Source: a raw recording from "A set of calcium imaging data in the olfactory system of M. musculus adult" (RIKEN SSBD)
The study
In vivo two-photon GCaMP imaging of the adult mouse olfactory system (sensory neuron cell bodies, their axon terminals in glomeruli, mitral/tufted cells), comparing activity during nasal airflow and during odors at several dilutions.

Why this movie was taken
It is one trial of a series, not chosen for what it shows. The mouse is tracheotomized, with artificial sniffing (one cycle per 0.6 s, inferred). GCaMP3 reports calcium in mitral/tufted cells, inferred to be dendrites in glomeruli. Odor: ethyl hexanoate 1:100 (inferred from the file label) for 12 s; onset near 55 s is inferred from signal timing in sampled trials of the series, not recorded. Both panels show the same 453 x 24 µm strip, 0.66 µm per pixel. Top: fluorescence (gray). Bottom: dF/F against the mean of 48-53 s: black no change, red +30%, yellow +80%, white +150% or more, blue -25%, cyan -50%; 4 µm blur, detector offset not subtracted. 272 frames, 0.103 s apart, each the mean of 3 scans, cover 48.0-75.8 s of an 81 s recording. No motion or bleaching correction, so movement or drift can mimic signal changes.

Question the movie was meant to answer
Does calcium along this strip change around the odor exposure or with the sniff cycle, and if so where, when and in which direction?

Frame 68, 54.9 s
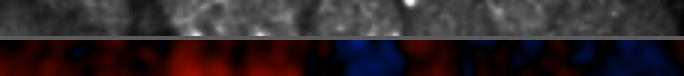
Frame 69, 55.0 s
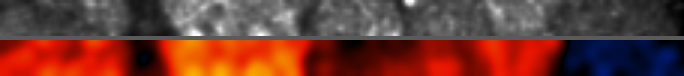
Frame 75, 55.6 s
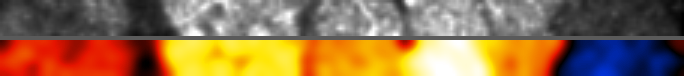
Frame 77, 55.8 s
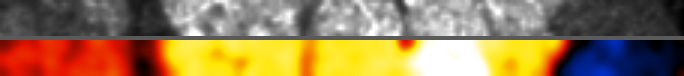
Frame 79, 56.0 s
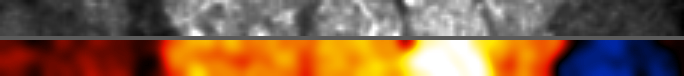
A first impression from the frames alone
One glomerulus goes from strong odor excitation to suppression during the odor, then builds a sniff-locked response after odor ends. Seen: the broad tufts are among the first to respond (54.9-55.0 s), peak near 100% at 56.2 s, shrink sniff by sniff, cross baseline near 59.8 s and stay about 10-11% low with almost no rhythm. Neighbours remain sniff-driven. From about 69.8 s, roughly 3 s after odor drive ends, their sniff peaks grow to 41-44%, several times the pre-odor size, still rising from 70 to 73.7 s. The opposite sign in neighbouring territories argues against bleaching or a strip-wide focus shift. Inference: sensitive receptor axons may fail (depolarization block or adaptation) at 1:100 and return as residual odor falls back into their working range, so the late response may be a low-dose response. Release or rebound from lateral inhibition is the main alternative. If the first is right, such a glomerulus would report falling concentration after a strong odor, a kind of after-image.

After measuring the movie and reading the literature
Smell unit falls silent, then answers after odor
In one mouse given a strong fruity odor for 12 seconds, one small processing unit of the olfactory bulb was strongly active for a few sniffs, fell below its resting level while the odor was still on, and about three seconds after the odor ended built up a new response to every sniff, in all four trials examined.

Tests first: axon-terminal imaging, a dilution series and an odor trace are needed for the proposed cause and were not available. The data come from one glomerulus in one field, in four trials of one odor at one dilution.

Within that limit the observation is solid, 4 of 4 trials. Glomerulus B is among the first to respond, about doubles its fluorescence, decays over several sniffs, crosses baseline at 59.1-60.1 s and stays 8-16% low. Its sniff rhythm falls from about 27% to 2-3%, then to near nothing after the odor. Neighbours A, C, D and E stay sniff-driven until they fall at about 67 s. At 69.4-70.1 s B starts again, reaching about twice its pre-odor rhythm on a raised mean. Peaks are still rising at the end in two trials and flat in the other two. Drift is a third of a native pixel at most, and neighbours move in opposite directions at the same time. Averaging three scans or cutting the clip could not create this, but the cut at 75.8 s hides how it ends.

Three measurements bear on cause. First, F, suppressed during odor, regains its rhythm at about 67 s in all trials, so release from the visible excited glomeruli does not explain B's extra wait. Second, and against a cause private to B, glomerulus C was excited throughout the odor yet also loses its rhythm at 67.5-70 s and regains it weakly at about 70 s, together with B; D loses it too and E is reduced. A shared after-effect, whether inhibition or receptor adaptation, therefore sets part of the timing. Third, B's returning rhythm is not the old airflow rhythm enlarged: it leads its pre-odor phase by 38-46 deg, which exceeds the shift of C, E and F by 16-35 deg (mean 26), and it slides 16-30 deg later between 70.6 and 74.8 s, more than the fit's bias in simulation. The absolute shift depends on the frame interval; the comparison does not.

A sensitive glomerulus silenced by strong odor and re-entering its range as odor clears fits these facts. Slow inhibition fits about as well, and no sign of residual odor was measured beyond a small tail in A. I hold the after-image reading at about one in three.

The source paper was not available. The nearest paper opened reports output glomeruli with on and off responses, 28 of 500, a dynamic not seen in input. Sensitive glomeruli that weaken at high dose are also known, as is receptor adaptation. What I did not find described is the whole sequence in one glomerulus: excitation, suppression during the odor, and a delayed sniff-locked return with a sliding phase.

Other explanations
1. Inhibition or slow depression, within B or shared across glomeruli, that outlasts the odor and lifts near 70 s: about 42%, level with the first. For: B goes below baseline; the rhythms of B and C return together; non-monotonic output glomeruli are attributed to inhibition in print; truncation by inhibition also gives an early phase. Against: F, suppressed during odor, regains rhythm at about 67 s in 4 of 4 trials, so simple release from the visible glomeruli that fall at 67 s does not fit B; C, D and E end below baseline without building a large response.
2. Rebound or off response made in the bulb without residual odor: about 13%. For: on-plus-off output glomeruli, not seen in input, are reported. Against: slow build over 4 s after a gap.
3. Bleaching, drift or focus: under 2%. Signs oppose between neighbours, shifts are small and the sequence repeats four times.
4. Glia or other slow neuropil signal: about 1% for B, because its late signal follows each sniff. The dark gap beside B has a slow rise peaking near 59-60 s and a bump at 68-69 s with at most a weak rhythm (2-8%, errors 1.1-2.7); source unknown.

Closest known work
Nearest opened: PMC8474650 (by keyword), mouse glomerular input and output. 28/500 output measurements had both on and off responses, 2/500 an off response only; these complex dynamics were not seen in input. Same: on then off in an output glomerulus. Differs: passages read do not describe suppression during a long odor or a sniff-locked response building about 3 s after it. Left as new: that sequence and the phase slide.
PMC11908152 (by keyword): nearly half of output glomeruli rise then fall with concentration, more so the sensitive ones; attributed to inhibition and described as not rapid adaptation. Differs: compared across doses; no after-odor return in the passages read.
Lecoq, Tiret and Charpak 2009, PMC6666444 (not in the open collection; only as cited): fast peripheral adaptation at high concentration; whether it shows late return is unknown.
PMC4585128 (by keyword): habituation after a 30 s odor attributed to reduced peripheral input.
PMC8369031 (review, by keyword): receptor spiking reduces to a few onset spikes at high dose.
PMC3578271 (by keyword): off and rebound responses in juxtaglomerular cells, a different cell type.
PMC9925048 (by keyword): offset motif in locust receptor neurons.
Depolarization block with after-odor firing in fly larva receptor neurons is a lead from memory; a search did not find it.

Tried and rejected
Corrected after re-check: my earlier phase shift of about 54 deg (90 ms) used a time step of 0.1025 s; with 27.8 s/271 it is 38-46 deg. The exact step is not recorded, so only the comparison with other glomeruli in the same frames is firm. Corrected: the post-odor silence is not specific to B; C and D share it.
Simulated bias: a rising mean with growing amplitude at constant phase gives a phase error of 2 deg or less (SD 2-7), so the slide is not made by the fit; points at or before 70.0 s are too weak and are not used.
Rejected: drift, saturation, duplicate frames; one bright dendrite, because both halves of B agree.
Made unlikely: release from visible neighbours alone.
Projection, averaging and excerpt: one optical plane in a 24 um strip, so tissue above or below could contribute but would not make sharp border-limited changes. Averaging three scans leaves about 6 samples per sniff and cannot create the rhythm. The clip ends at 75.8 s, so the plateau and decay are not seen, and only the 48-53 s baseline was available.

